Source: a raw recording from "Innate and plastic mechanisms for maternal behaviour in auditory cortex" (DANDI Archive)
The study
Mouse pups away from the nest emit ultrasonic distress calls, and virgin females can learn to retrieve them while co-housed with a mother and litter. The authors imaged calcium in excitatory or inhibitory neurons of the auditory cortex of female mice during pure tones, recorded pup calls and calls morphed in speed, to ask how much of the cortex's sensitivity to pup calls is innate and how experience and oxytocin shape it.

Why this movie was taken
It is one recording of many, not chosen for what it shows. It is a baseline session from mouse NV25 (C57BL/6), a pup-naive virgin female, before co-housing. Pure tones in half-octave steps were played; sound times are not stored, so changes cannot be matched to particular tones. Two-photon imaging in vivo of a calcium indicator (type not recorded) in inhibitory neurons; a cell brightens as calcium rises with firing. One grey panel with fixed contrast, 232 frames about 0.26 s apart, 0 to 59.14 s, cut from raw frames 554-787 of 1450. A centred 3-frame running mean (0.8 s) and slight spatial smoothing blur fast events. Motion and bleaching are uncorrected, so shifts may be tissue movement. Scale not recorded; the picture may be rotated or mirrored.

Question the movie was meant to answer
Do inhibitory neurons in the auditory cortex of a pup-naive female change in brightness while pure tones are played, and if so which cells, when and for how long?

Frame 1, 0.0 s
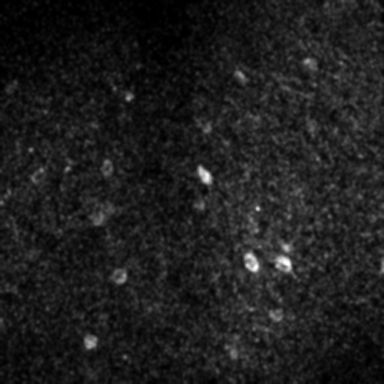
Inhibitory neurons of the auditory cortex, a sparse minority among unlabelled excitatory cells, are being watched as this pup-naive female hears pure tones. In auditory cortex generally, thalamic and local excitatory input drives such neurons to fire. Calcium then enters through voltage-gated channels, the indicator brightens, and the cells release GABA that limits the size, duration and tuning of their neighbours' responses. Calcium is cleared more slowly than spikes occur, so each burst of firing should leave a rise outlasting it. The recording asks which cells are recruited by tones before any maternal experience.

About a dozen or more somata are scattered through a grainy neuropil of fine processes. Several are rings, because the indicator fills the cytoplasm and is largely kept out of the nucleus. Three cells stand out: two neighbouring ring-shaped somata, one with a short stretch of process, probably a dendrite, and a spindle-shaped soma some distance away. Most others are dim. The bright three may hold more calcium from recent firing, but they could equally express more indicator or sit better in focus; the spindle cell's filled look could mean an optical section that misses its nucleus. One frame gives only a starting level, so no response can be claimed yet.

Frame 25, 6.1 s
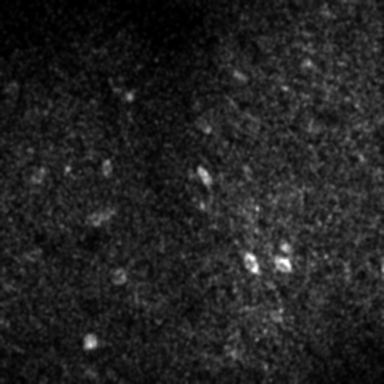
One inhibitory neuron has fired a burst, or several close together, and is now clearing the calcium. It is a round soma that was only moderately bright at the start and lies well away from the bright pair, with a dim ring-shaped cell as its nearest clear labelled neighbour. It was slightly brighter by 1 s, peaked near 2 s and faded over about 4 s, almost back to its starting level at 6.1 s. Fast rise and slow fall fit calcium entering with spikes, then being pumped out and released by the indicator. Its nearest neighbour and the bright pair stayed nearly steady, so tissue movement is an unlikely cause.

A tone in its preferred range may have driven it, but spontaneous firing would look the same. The three brightest cells show no comparable transient; the spindle cell only wavers and looks somewhat dimmer, so resting brightness did not predict which cell became active.

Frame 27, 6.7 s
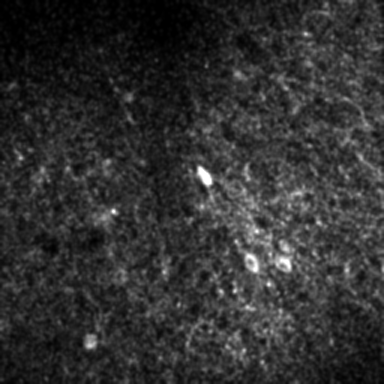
The inhibitory network may be entering a shared burst of activity. Over about half a second the spindle cell goes from moderate to the fixed-contrast ceiling, and fine processes brighten across much of the field, most clearly between it and the bright pair. A common volley, from a tone or a spontaneous upswing, could load dendrites and axons with calcium while driving this soma hard. Dark, soma-sized gaps now stand out in the neuropil, probably unlabelled cell bodies or vessels.

The tissue has probably also shifted in depth, perhaps because the animal moved. The bright pair stay in place, but their nuclei look more sharply hollow. Several dim somata fade, including the ring near the earlier round responder, while new curved processes and a faint ring near the spindle cell appear. Refocusing alone could therefore produce part of the rise, and the fading somata need not be inhibited. A slow decay in the spindle cell, outlasting the return of the original focal plane, would favour firing.

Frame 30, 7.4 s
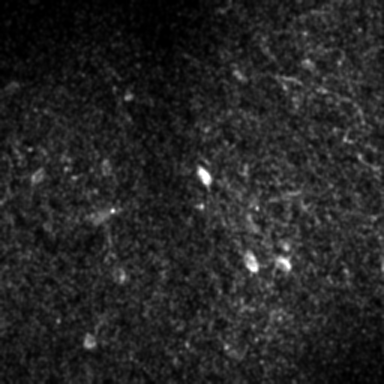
The spindle-shaped inhibitory neuron probably did fire, because it still holds a high calcium signal while the tissue settles back toward its earlier depth. Dim somata that had faded at 6.7 s return by 7.4 s, including the ring near the earlier round responder. The faint ring beside the spindle cell and the curved processes are lost over the same interval. The spindle soma nonetheless stays close to the display ceiling, as expected if calcium is cleared over seconds after a burst. That ceiling hides the early decay, and the plane may not have returned exactly, so the case is stronger but not closed.

The shared burst suggested earlier now looks weaker: the fine processes dim across the field within about half a second, in step with the refocusing, so much of their brightening was probably a change of plane. The bright pair look less hollow, one now crescent-shaped, which fits a different slice through the same cells better than new firing.

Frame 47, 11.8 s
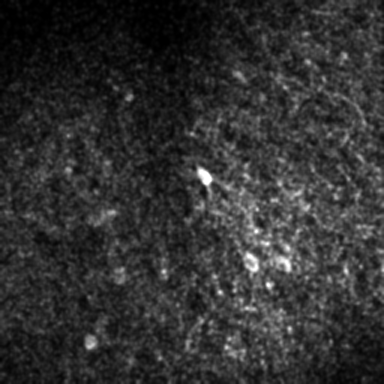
The round inhibitory neuron that fired early in the recording has probably fired again. It stays moderate until about 9 s, brightens by 9.7 s, is near its brightest at 10.2 to 11.0 s, and is falling at 11.8 s. The dim ring beside it changes little, which argues against a focus shift for the rise. Its two peaks lie about 8 s apart, as repeated drive by a preferred tone or spontaneous bursting could produce.

The spindle neuron faded over 1.5 to 2 s after 7.4 s, outlasting most of the refocusing and so favouring real firing. By 11.8 s it is back at the ceiling, and the neuropil brightens strongly between it and the bright pair and beyond them. The pair's somata do not rise with it. A renewed volley into dendrites and axons is plausible, but the plane has moved again: dim rings far from the pair fade and curved processes return. Movement and arousal-linked activity may coincide, so this second spindle rise remains unproven.

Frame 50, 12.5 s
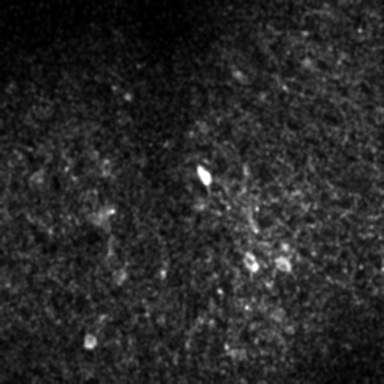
The spindle-shaped inhibitory neuron probably fired in this second episode too: it stays at the display ceiling to 12.5 s while the tissue slides back in depth. The shift shows as the long curved processes fade out between 12.0 and 12.5 s, while dim somata far from the bright pair become clearer. This is the same order as at 6.7 to 7.4 s, with a soma signal that outlasts the movement. Both of its rises came with a shift, so activity tied to the animal's own movement or arousal is as plausible as a tone response.

The neuropil dims within about half a second, most clearly around and beyond the pair. Thin processes generally clear calcium faster than somata because they have more membrane per volume, but refocusing explains this at least as well. The pair's somata hold their brightness, with no sign of a burst. The round responder now looks more ring-like, probably from the new optical section, so its decay cannot be timed cleanly here.

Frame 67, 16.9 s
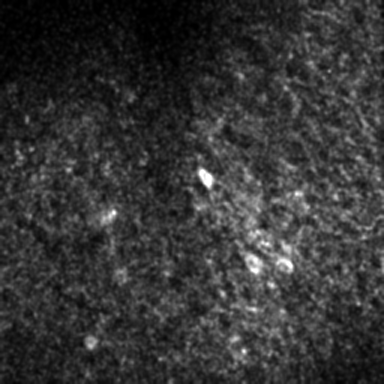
The spindle neuron's second burst now looks well supported: with the bright pair and dim distant somata broadly steady, it declines from the display ceiling at 12.5 s to a moderate level by about 15 to 16 s, as expected of calcium clearance. Processes between it and the pair also fade gradually until 16.1 s, so my earlier attribution of the neuropil change mainly to refocusing was probably too strong; some of these dendrites or axons likely carried real calcium.

The round neuron may have fired twice more, but weakly: it rises by about a fifth near 14.1 s, dips near 15 s and rises by about a quarter near 16 s, while its dim ring changes less.

A third episode follows by 16.9 s. The spindle soma and widespread neuropil brighten, but the round cell dims, its ring loses contrast and new curved outlines appear above the pair, marking another depth shift. Episodes near 6.7, 11.8 and 16.9 s suggest a roughly 5 s rhythm, which regularly timed sounds could produce, perhaps with sound-triggered movement; periodic movement alone remains possible.

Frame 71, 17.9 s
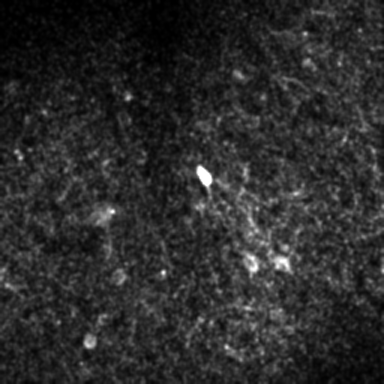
The spindle-shaped inhibitory neuron probably fires hard in this third episode, and its calcium stays high while the surrounding signal falls. Its soma still has a slightly dimmer centre at 16.9 s, is filled to the display ceiling by 17.2 s and remains there at 17.9 s, with a short process, probably a dendrite, now clear at its lower tip. Processes between it and the bright pair, and across much of the field, peak around 17.2 to 17.4 s and then dim. A brief shared input is plausible, with thin neurites clearing calcium sooner than the soma.

Depth is changing as well, so neither the neuropil's time course nor the dendrite's appearance is purely calcium. The round cell and its dim ring are faint at 17.2 to 17.4 s and clearer by 17.9 s. One of the pair turns from a ring into an angular soma with tapering corners, probably a section where its dendrites leave; neither shows a clear burst. The spindle cell's decay must still confirm its firing.

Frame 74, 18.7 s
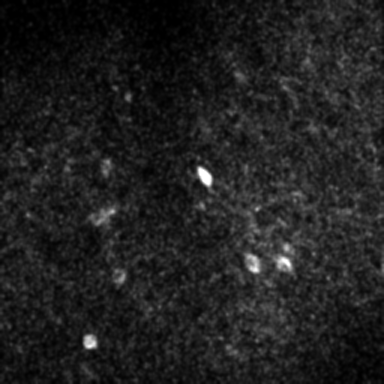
The spindle-shaped inhibitory neuron still holds a heavy calcium load about 1.5 s after its soma filled to the display ceiling, while the processes around it go quiet. Its soma is only slightly narrower at 18.7 s, as if clearance has begun at its edges, although a changed optical section could do the same. The short process at its lower tip is nearly lost by 18.2 s, and the neurites toward the bright pair fade steadily until 18.7 s. Thin neurites clearing calcium first would fit.

The tissue is also sliding back to its earlier depth: a small bright spot, probably a cut neurite, disappears after 18.2 s, a dim soma beyond the spindle cell emerges, and the pair return to ring and arch shapes. The neuropil loss is therefore probably part clearance, part refocusing. The round neuron brightens by 18.2 s and stays bright, but its neighbouring ring also sharpens, so a new burst there is unproven.

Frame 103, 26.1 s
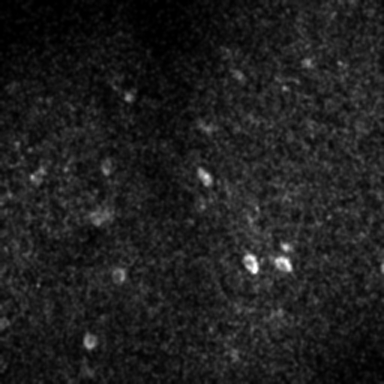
The spindle-shaped inhibitory neuron clears its third calcium load, confirming that it fired. Its soma falls from the display ceiling at 18.7 s to clearly narrower and dimmer at 20.0 s and moderate by 21.2 s, while the bright pair remain visible as rings or arches. It then stays near that level to 26.1 s, without another large burst and without the widespread neuropil surge of the earlier episodes. The 5 s rhythm I suggested therefore did not continue in this cell: a tone outside its preferred range could explain the gap, as could an absence of the movement or arousal that accompanied its earlier bursts.

The round neuron loses about half its signal between 19.7 and 21.2 s. Its neighbouring ring loses only about a fifth, so calcium clearance probably explains most of the dip and a small shift the rest. It then fires a short burst, rising by about two thirds within a second to a peak near 24.1 s and back down by 24.8 s, while the ring and the pair stay nearly level. By 26.1 s it is a dim ring. The small body beside the pair looks slightly brighter and sharper by the end, but slow refocusing could do this.

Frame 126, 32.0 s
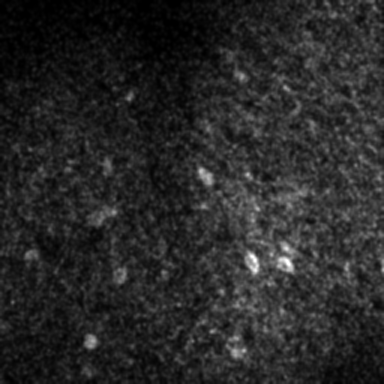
The 5 s rhythm seems to return in the neuropil but not in the spindle neuron, suggesting a recurring event that recruits different cells each time. Processes around and beyond the bright pair brighten by 27.1 s and fade over 1 to 2 s. They brighten again at 32.0 s, about 5 s later and in step with the episodes at 6.7, 11.8 and 16.9 s. The spindle soma stays moderate through both, as a tone-selective cell might if the tones differed. At 32.0 s curved processes mark another depth shift, so refocusing alone does not drive this soma to the ceiling; that supports its earlier bursts, though a slightly later rise is possible.

The round neuron very probably fires twice, peaking near 28.9 and 30.3 s with a dip between, beside its steady ring. A third inhibitory neuron probably fires as well: a small dim soma well beyond the pair, on the side away from the spindle cell, brightens from about 28.7 s, roughly doubles by 30.5 s and has lost much of the gain by 31.2 s. The neuropil, the ring and the pair stay level over those seconds, so a change of plane is a poor explanation for its rise. The pair show no burst.

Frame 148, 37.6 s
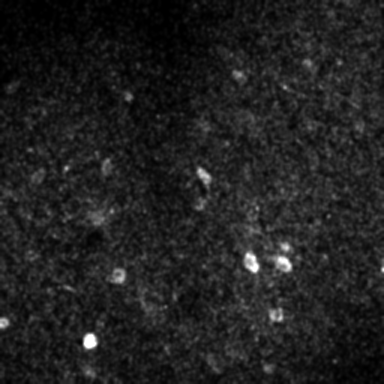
The round inhibitory neuron is probably entering its strongest firing yet. It dips at 33.0 s, rises modestly at 33.8 s and falls by 34.8 s, then climbs from 35.8 s to the display ceiling at 37.6 s. The climb begins before the neighbouring cells change, so calcium entry is likely, but the last step is less certain. By 37.6 s its neighbouring ring has brightened by about half, a ring-shaped soma has emerged on the far side of the pair from the spindle cell, and another has appeared at the field's edge. Several cells sharpening together suggests refocusing. However, the neuropil does not take on the look of the earlier shifts, so some shared recruitment of these cells is not excluded.

The spindle neuron does brighten at 33.0 s, about a second after the neuropil began rising, and settles by 33.8 s. I was therefore too quick to leave it out of the 32.0 s episode; it may have fired weakly. Processes around the pair fade over the next 2 to 3 s. At 37.6 s, when another 5 s step is due, the neuropil around the pair stays dark and only that near the round cell lifts by about a quarter, while the spindle soma stays moderate. Any episode on this step is weak and local.

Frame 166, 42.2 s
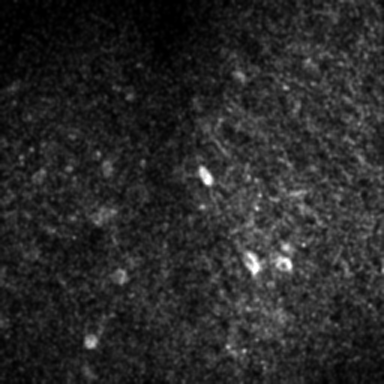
The round inhibitory neuron did fire strongly, probably in two bursts, and a new shared episode now begins around the spindle neuron. The round soma falls by about two fifths between 37.5 and 38.7 s. Part of that may be refocusing, since the rings that had sharpened with it fade too. It then climbs again to the ceiling by 39.9 to 40.7 s beside its dim, fairly steady ring, so renewed spiking probably topped up its calcium. Its decline starts by 41.2 s, while the ring and neuropil are still level, and has taken about 30 percent by 41.7 s; this is calcium clearance. The last part of the fall, to 42.2 s, is less certain, because its neighbour blurs and a process appears nearby, marking another change of plane.

The spindle neuron stays moderate until 41.5 s, then fills to near the ceiling at 42.2 s as neurites brighten around and beyond the pair, whose somata show no clear burst. This comes about 10 s after 32.0 s, two 5 s steps, so the rhythm may continue with some cycles weak or silent, as if tones on a fixed schedule differed in effectiveness. Movement with each sound remains possible, and the spindle cell's decay must confirm its firing.

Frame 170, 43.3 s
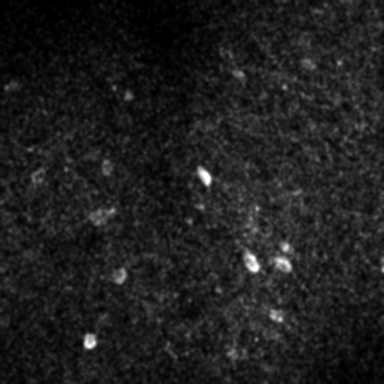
The spindle neuron has probably fired its fourth strong burst, and it still holds the calcium while the shared episode around it ends. Its soma is fullest at 42.5 to 42.8 s, when a thin process, probably a dendrite, runs from its lower tip toward the bright pair. By 43.3 s that process is lost, but the soma remains at or near the display ceiling. The neuropil peaks at about 42.5 s and falls within 0.5 to 0.8 s, as brief input to fast-clearing neurites could produce.

The tissue is returning in depth over the same interval, so refocusing must account for part of that fall. Distant rings sharpen, and a diffuse patch beyond the pair resolves into a probable soma. The round neuron rebrightens by 43.0 s as its neighbouring ring also sharpens. By 43.3 s it has regained only about the level it had reached at 41.7 s, after much of its calcium had cleared but before the plane moved. Defocus therefore explains the last part of its dip, and a new burst is not needed. The pair change outline without a clear burst.

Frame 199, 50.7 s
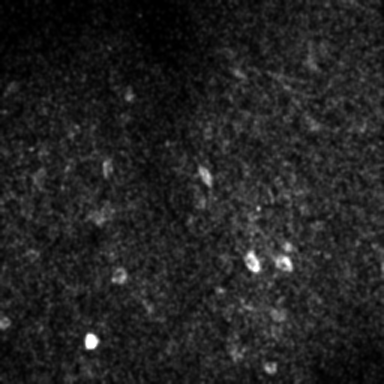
The round inhibitory neuron very probably fires two more bursts, and a third neuron joins the second. The spindle neuron clears its fourth load, moderate again by 44.5 s, which confirms that it fired near 42 s. The round soma rises by more than half near 45.3 s and clears by 46.9 s. It then fills to the display ceiling by 47.6 s beside a ring that stays level, so calcium entry fits better than refocusing. It loses about a third by 49.9 s and is full again at 50.7 s, but the ring brightens with that second rise, so part may be a change of plane.

The small soma well beyond the pair, which rose near 30 s, about doubles from 47.1 s to a peak at 48.2 s and fades over 2 s. The pair, ring, spindle cell and neuropil are steady, so it probably fired with the round cell. Two dim ring-shaped cells toward the field's edge appear too, and for them a shift is as likely.

A shared neuropil episode comes at 46.1 to 46.9 s with a small sideways shift, about 4 s after the last and over a second before the next 5 s step. The spindle cell does not burst with it. This off-step event could be spontaneous or movement-linked. The pair show no clear burst.

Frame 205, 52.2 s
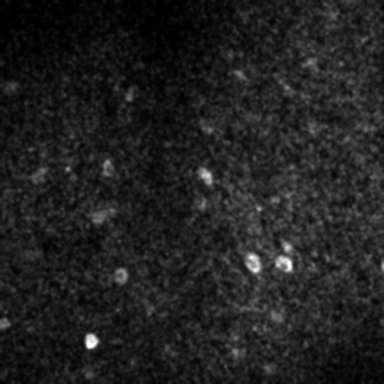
The round inhibitory neuron is slowly clearing calcium from its latest burst. Its soma is fullest at about 50.7 s, then loses about a fifth of its signal by 51.7 s and levels off, with a faintly dimmer interior at 52.2 s. Its neighbouring ring fades slightly from its own brief sharpening at 50.7 s, so a small return of focus may contribute. The signal had already sagged and recovered between 48 and 50.7 s, which suggests renewed spiking and not one brief volley, although the ceiling hides part of each peak.

The spindle neuron remains moderate, with no new burst. The next 5 s step would fall near 52 s. Grain in the neuropil around and beyond the bright pair lifts slightly at 52.2 s, but this is within frame-to-frame flicker, so a new shared episode cannot yet be claimed.

The pair turn lumpy from 50.9 to 51.5 s and return to rings without clear brightening, and the small soma well beyond them has faded near its resting level, as expected if the calcium from its 48 s burst has been cleared.

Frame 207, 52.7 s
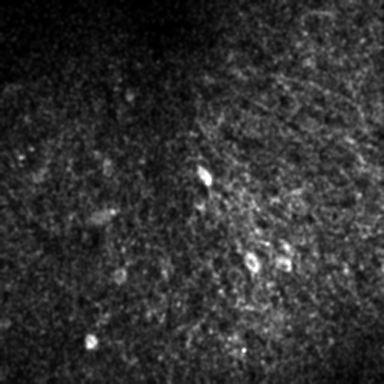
A new shared episode is beginning, and the spindle-shaped inhibitory neuron is probably firing with it for a fifth time. Its soma goes from moderate at 52.2 s, through slightly brighter at 52.5 s, to the display ceiling at 52.7 s, with a thin process, probably a dendrite, at its lower tip. Neurites between it and the bright pair, and beyond the pair, brighten over the same half second. The faint neuropil lift I set aside at 52.2 s was probably its first sign. It comes about 10 s after the episode at 42.2 s, so the 5 s timing holds despite the off-step neuropil event near 46.4 s and with one step skipped, as scheduled sounds of differing effectiveness could produce.

The tissue is also shifting in depth: long curved processes and faint rings appear, while dim distant somata lose contrast. Some of the neuropil rise is therefore refocusing, and the spindle cell's decay must confirm its burst. The round neuron dims slightly while its neighbouring ring does not, as clearance would give, but the change is small and the background is rising. The pair show no clear burst.

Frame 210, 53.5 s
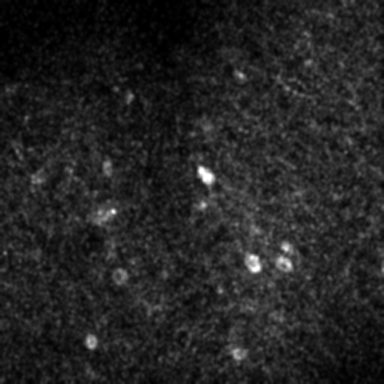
The spindle-shaped inhibitory neuron very probably fired in this fifth episode, and it keeps a heavy calcium load while the signal around it collapses. Its soma stays at the display ceiling to 53.5 s and looks broader, though a new optical section could widen it. Neurites around and beyond the bright pair remain bright to 53.0 s, then fade within about half a second. Brief input to fast-clearing processes would fit, but the tissue is also returning in depth: long curved processes fade as two distant somata emerge, one well beyond the pair. The spindle cell's slow decay is still to come.

The round neuron is now clearing the calcium from its long burst. It goes from a filled soma to a dimmer ring by 53.5 s while its neighbouring ring holds or sharpens, so defocus, which I could not exclude at 52.7 s, is now less likely. The pair become lumpier without a clear burst.

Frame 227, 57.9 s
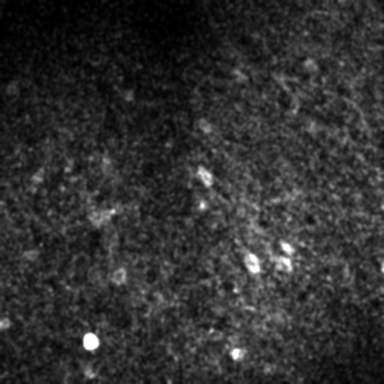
A third inhibitory neuron takes its turn, while the spindle neuron finishes clearing calcium from its fifth burst. The small soma well beyond the pair, which rose near 30 and 48 s, keeps brightening from 54.0 s, about doubles by 55.3 s and eases by 56.1 s. Neuropil, ring and pair are steady then, so it very probably fired. The round cell rises only modestly beside it. The spindle soma is moderate by about 55 s, confirming that it fired near 52.7 s.

The round neuron then very probably fires its strongest burst, jumping at 56.3 s before its neighbouring ring has changed and reaching the display ceiling by 57.1 s. The small far soma rises again to its own peak near 57.4 s. From about 56.8 s the ring, two dim cells and one of the pair brighten as well, so a change of plane or a wider recruitment overlaps the later part.

A shared episode begins by 57.9 s, about 5 s after the last: neuropil brightens around and beyond the pair. The round cell's rise started over a second earlier, so this episode did not trigger it. The spindle soma is only starting to brighten. Curved processes reappear, so part of the neuropil rise is a depth shift. The small body beside the pair has brightened strongly, by about three quarters, and may be active too.

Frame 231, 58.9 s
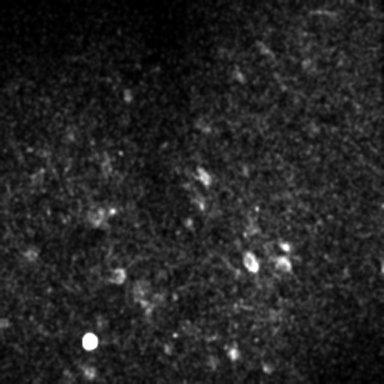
The shared episode ends after recruiting the spindle neuron only weakly. Its soma brightens by about half, peaks at 58.1 s with the neuropil and is almost back to its resting level by 58.9 s, without the long-held load of its five strong bursts. This resembles its small rise at 33 s, and refocusing or bright surrounding neurites could supply part of it. A cell answering the same event strongly or weakly would suit an input whose effectiveness varies from one presentation to the next, such as different tones.

Neurites around and beyond the bright pair fade to a dark background by 58.9 s. Part of the fade is again a depth change, because a diffuse soma emerges between a sharpening dim ring and the pair from 58.4 s. The small body beside the pair stays bright after the neuropil has faded, so it may hold calcium of its own, while the small soma well beyond the pair begins to dim as it clears.

The round neuron stays filled to the display ceiling as cells around it change focus; its clearance is not seen. The pair shift between ring and arch shapes without a clear burst. Three cells therefore carry the repeated, well-supported transients, but whether tones, spontaneous firing or movement drove them remains open.

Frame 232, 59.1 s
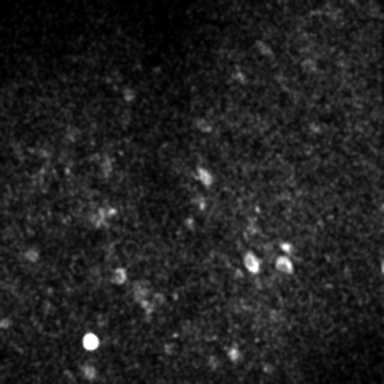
The round inhibitory neuron ends the recording still loaded with calcium, while most of the network goes quiet. Its soma remains filled to the display ceiling, as it has since 57.1 s. Two seconds at the ceiling fits slow clearance, further spikes or both, and its decay falls outside this clip. The spindle neuron is back near its moderate level after its brief rise at 58.1 s. The small soma well beyond the pair is still clearing, down by over 40 percent from its 57.4 s peak.

A few thin neurites beside the bright pair lose a little more contrast, and the pair keep their ring and arch shapes without a burst. Over a quarter of a second, with frames averaged in time, this is too small to separate final clearance from settling focus.

The three responsive cells show transients lasting seconds, with the spindle cell active at largely different times from the other two. That shows selective recruitment in a pup-naive female, but without sound times it cannot show tone tuning.

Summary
In auditory cortex, inhibitory neurons fire when thalamic or local input drives them. Spikes let calcium in, the indicator brightens, and pumps clear the calcium over seconds, while released GABA restrains neighbouring cells.

Here, three inhibitory neurons carried the well-supported transients. The spindle-shaped cell fired strongly near 6.7, 11.8, 16.9, 42.2 and 52.7 s, and perhaps weakly at 33 and 58 s; each strong load cleared over roughly 2 to 4 s. The round cell rose near 2, 10.8, 24, 29 to 30 and 45 s, and weakly at other times. It was at or near the display ceiling around 37.5, 40, 48 and 50.7 s, with partial falls between, and from 57 s to the end. A small soma well beyond the pair rose near 30, 48, 55 and 57 s, mostly with the round cell.

Fine neurites brightened for about a second near 6.7, 11.8, 16.9, 27, 32, 42, 46.4, 52.7 and 58 s, mostly with tissue shifts in depth. Part of that signal is therefore refocusing. The bright pair stayed bright without clear bursts, and most other somata could not be separated from changes of focal plane.

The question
The movie answers it partly. Some inhibitory neurons do change brightness during the tone session: clearly three, for seconds at a time. The spindle cell is full at 12.5 s but moderate at 32.0, 52.2 and 59.1 s. The round cell is moderate at 0, 12.5 and 32.0 s but full at 50.7 and 59.1 s. The small far soma is dim at 52 s and about three times brighter at 57.4 s. The spindle cell's slow decays, and the other two cells' rises while the ring, pair and neuropil stayed level, argue against movement alone. Responses in other cells are unresolved because of depth shifts and dim signal. Without sound times, tone-evoked firing cannot be separated with certainty from spontaneous or movement-linked firing.

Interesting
1. All seven spindle rises and every shared neurite episode except that at 46.4 s fall within about 0.3 s of a 5.1 s grid, with some steps weak or missing. Another tone recording from this mouse and one from a second mouse show the same spacing; a third mouse shows it only weakly, and a pup-call recording from this mouse does not. The tone schedule is therefore the likely pacemaker. Whether sound drove the cells directly is uncertain, because sounds also evoke small body movements that carry cortical activity with them, as shown in visual cortex (PMC9905016). Sound times, face or body video and a calcium-insensitive reference fluorophore would test this.

2. The round cell's peaks do not keep to that grid, whereas the spindle cell's do. The round cell may be driven by spontaneous activity or internal state, or be a different inhibitory subtype; the small far soma often rises with it. Confidence is low to moderate, because defocus during episodes can dim the round cell and shift its apparent peaks. Motion-corrected traces, tuning curves and later subtype staining would help.

3. The pair are among the brightest somata at rest yet show no clear burst; one varies by at most a fifth or so and the other by about a third, mostly with the neuropil. They could fire steadily, hold more indicator, or prefer sounds not effective here. I am fairly sure they lack large transients, but not why. Targeted electrical recording, or a broader set of sounds including pup calls, would distinguish these.

